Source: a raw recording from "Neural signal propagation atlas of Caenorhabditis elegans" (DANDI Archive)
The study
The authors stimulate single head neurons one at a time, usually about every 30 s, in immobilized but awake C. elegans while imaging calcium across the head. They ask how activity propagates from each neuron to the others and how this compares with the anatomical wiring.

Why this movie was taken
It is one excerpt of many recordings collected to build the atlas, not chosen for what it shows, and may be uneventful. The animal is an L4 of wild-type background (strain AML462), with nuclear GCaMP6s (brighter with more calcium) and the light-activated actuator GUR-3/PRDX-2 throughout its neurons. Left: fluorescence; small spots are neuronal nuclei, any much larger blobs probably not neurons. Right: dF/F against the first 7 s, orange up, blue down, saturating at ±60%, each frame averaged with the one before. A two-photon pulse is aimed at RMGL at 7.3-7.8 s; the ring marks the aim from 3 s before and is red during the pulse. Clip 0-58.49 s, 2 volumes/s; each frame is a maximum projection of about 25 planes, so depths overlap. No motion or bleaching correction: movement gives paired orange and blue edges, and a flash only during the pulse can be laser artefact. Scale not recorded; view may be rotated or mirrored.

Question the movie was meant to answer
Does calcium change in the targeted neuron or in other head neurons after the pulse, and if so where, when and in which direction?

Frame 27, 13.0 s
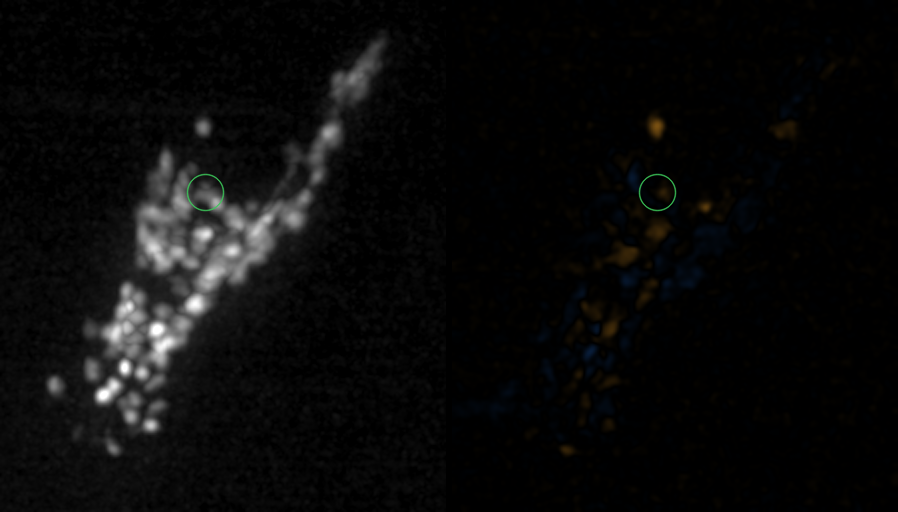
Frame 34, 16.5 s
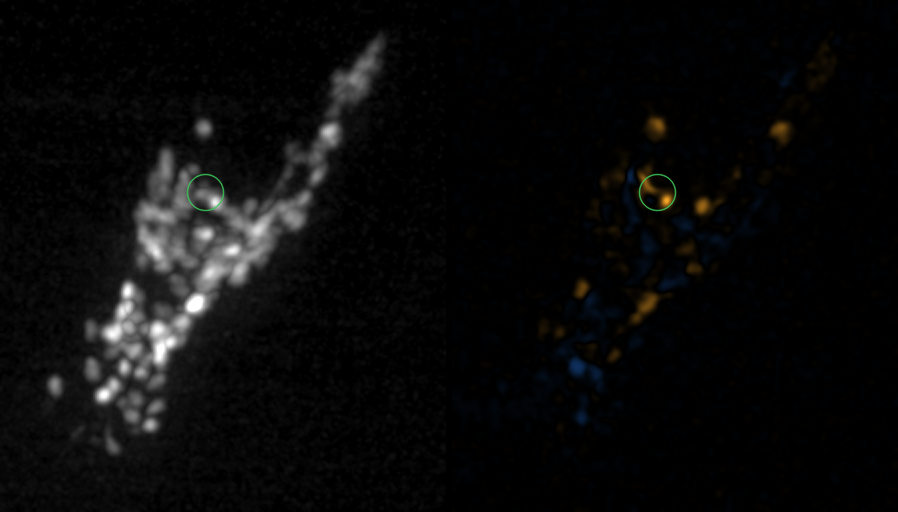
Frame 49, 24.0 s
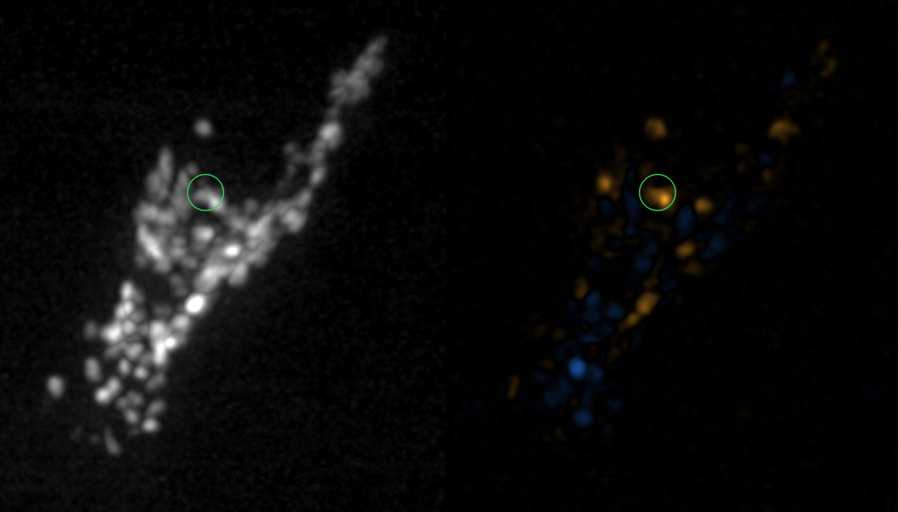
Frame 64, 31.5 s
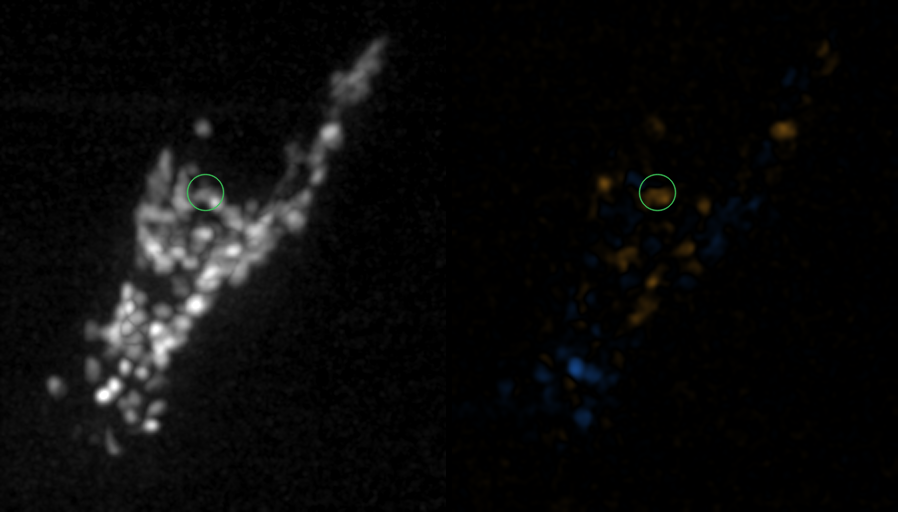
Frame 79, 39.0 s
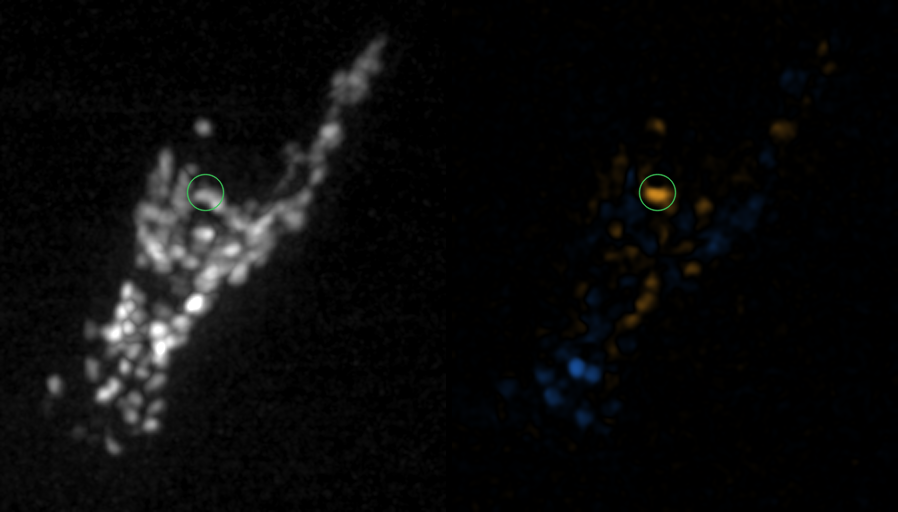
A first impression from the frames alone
Slow, smooth, one-off calcium transient at the aim point, starting about 6 s after the pulse. Seen: the nucleus rises from about 13.5 s, peaks near +65% at 18-19 s, falls to half by about 27 s and reaches baseline by about 43 s. It has no lasting paired negative edge, and the surrounding tissue flips posture without copying this time course. Inference: this is the most calcium-like waveform in the movie. It could be a delayed RMGL response (slow GUR-3/PRDX-2 signalling), a close neighbour driven by RMGL, a response to the tissue twitch at 9-12 s, or a spontaneous event. A delay this long would suggest slow signalling or network recruitment and not direct depolarisation.

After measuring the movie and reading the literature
Nucleus beside the laser aim brightens late
About four seconds after a laser pulse aimed at one worm neuron, a nucleus beside the aim point slowly brightened by about 80% and faded over half a minute; 4 of 9 pulses in other recordings gave the same delayed rise near the aim, so this is probably an ordinary response to stimulation, though which cell responded is unsettled.

A nucleus beside the RMGL aim point shows a slow calcium-like transient. It stays near baseline for about four seconds after the pulse, rises from about 11.5 s, peaks near +85% at 19 s, halves by 28 s and decays with a time constant near 14 s. The first reader's description holds, except that onset is nearer four than six seconds and the peak is higher. This is one nucleus and one pulse.

What could not be tested comes first. There are no repeats of this pulse, no animals lacking the actuator, no colour identification and no 3D track, and only seven seconds precede the pulse. Cause and identity are inferred.

The transient is unlikely to be made by movement: it is one compact spot without a negative partner, and local shifts stay below half an enlarged pixel. It follows a posture change at 9-11 s, but later excursions evoke nothing. The movie is a depth projection, so a slow focal shift of a hidden nucleus is not excluded, and the brightest point moves 2-3 enlarged pixels as it brightens. Frame averaging affects only the right panel, which I did not measure.

The first reader took the delay to suggest slow signalling or recruitment and not direct depolarisation. In other animals 4 of 9 pulses gave a delayed rise near the aim, with lags of 3.5-4.25 s against 3.95 s here; three of those nuclei, including AIZR and M2R, lie within about one raw pixel of the aim. Moving the aims to random nuclei gives 0.44 such pulses on average, against 5 of 10 observed. So delay alone does not point to recruitment.

Several results go the other way. Five other pulses gave no such rise. Only 2 of 7 nuclei at 3-8 raw pixels from an aim responded, this one included, and both drop out at a stricter threshold. The ring-centre spot has a different, slower course. Two other nuclei in this movie began rising at or before the pulse. The criterion was chosen after seeing the traces, and sham windows follow pulses. I therefore put an evoked response at about 80%, the targeted cell at 45% and a neighbour at 35%.

The source paper requires an autoresponse for inclusion and plots such responses as a class. I found no four-second latency stated, but its figures and supplement were not available. The TWISP paper describes similar evoked transients. This is most likely an ordinary case of the experiment working; 3D traces across repeated RMGL pulses would settle which cell responded.

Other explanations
1. Close neighbour, recruited or hit off-target (about 35%, counted within evoked). For: the 7.5 px offset, the different ring-centre signal, the shifted brightest point. Against: the lag matches 3 clear on-aim responders, so the delay alone does not call for an extra signalling step.
2. Spontaneous or ongoing activity (about 12%). For: 3 of 58 nuclei in this movie are raised after the pulse, and the other two, (203,127) and (251,206), begin at about 5-9 s, at or before the pulse and ahead of this nucleus; (328,132) also rises early. Against: 0 of 870 later windows in this movie.
3. Response to the 9-11 s tissue twitch (about 5%). For: it precedes onset directly, and the aim-region pattern drops to 0.86. Against: posture excursions at 32.5-33.5, 40.5-44, 46 and 51 s evoke nothing; three of the four delayed responders elsewhere had little local movement (pattern correlation at least 0.93). The fourth, other6 38.3 s, did move (0.85), which goes against this exclusion.
4. Motion, focus or overlap artefact (about 3%). A slow depth shift of a hidden bright nucleus cannot be excluded in a projection; the compact spot, small shifts and smooth decay argue against it.

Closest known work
PMC10632145 (opened) is nearest: same dataset, stimulus and indicator, with the autoresponse as inclusion criterion. Left as new: only this one trial and the onset lag of about 3.5-4.3 s measured here in 5 nuclei, which may be in figures or supplement I could not see.
PMC11228852 (TWISP, opened): same strain and 850 nm pulses; Fig. 8 shows evoked activity (AIYL with AIMR/AIML); says GUR-3-dependent GCaMP6s transients have rise and fall times like odour responses; no onset latency or RMG case in the passages read.
PMC9521893 (opened): light responses of I2 within 10-15 s and PHA about 30 s to return to steady state; native neurons, wide-field blue light, GCaMP3.
PMC4440410 (opened): RMG calcium driven by URX oxygen input, and ChR2 stimulation of RMG; different actuator, no single-pulse transient of this kind in the passages read.

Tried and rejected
- Motion or overlap as the main cause: not supported by change images, flux, registration or posture correlation, though a depth shift remains possible.
- Ring overlay: result holds in ring-free pixels.
- Pulse flash to find which cell was hit: uninformative. This nucleus -0.9 counts (sd 7.2), ring centre +8.6 (sd 6.9), neither significant.
- Delay as evidence for network recruitment: not sufficient, since on-aim responders show the same lag.
- No delayed step by this test near five aims: IL1VR (other3), RMDDL (other5), RMDDR (other6) and the second pulses of other4 and other5.
- Two searches for a published latency gave nothing specific.

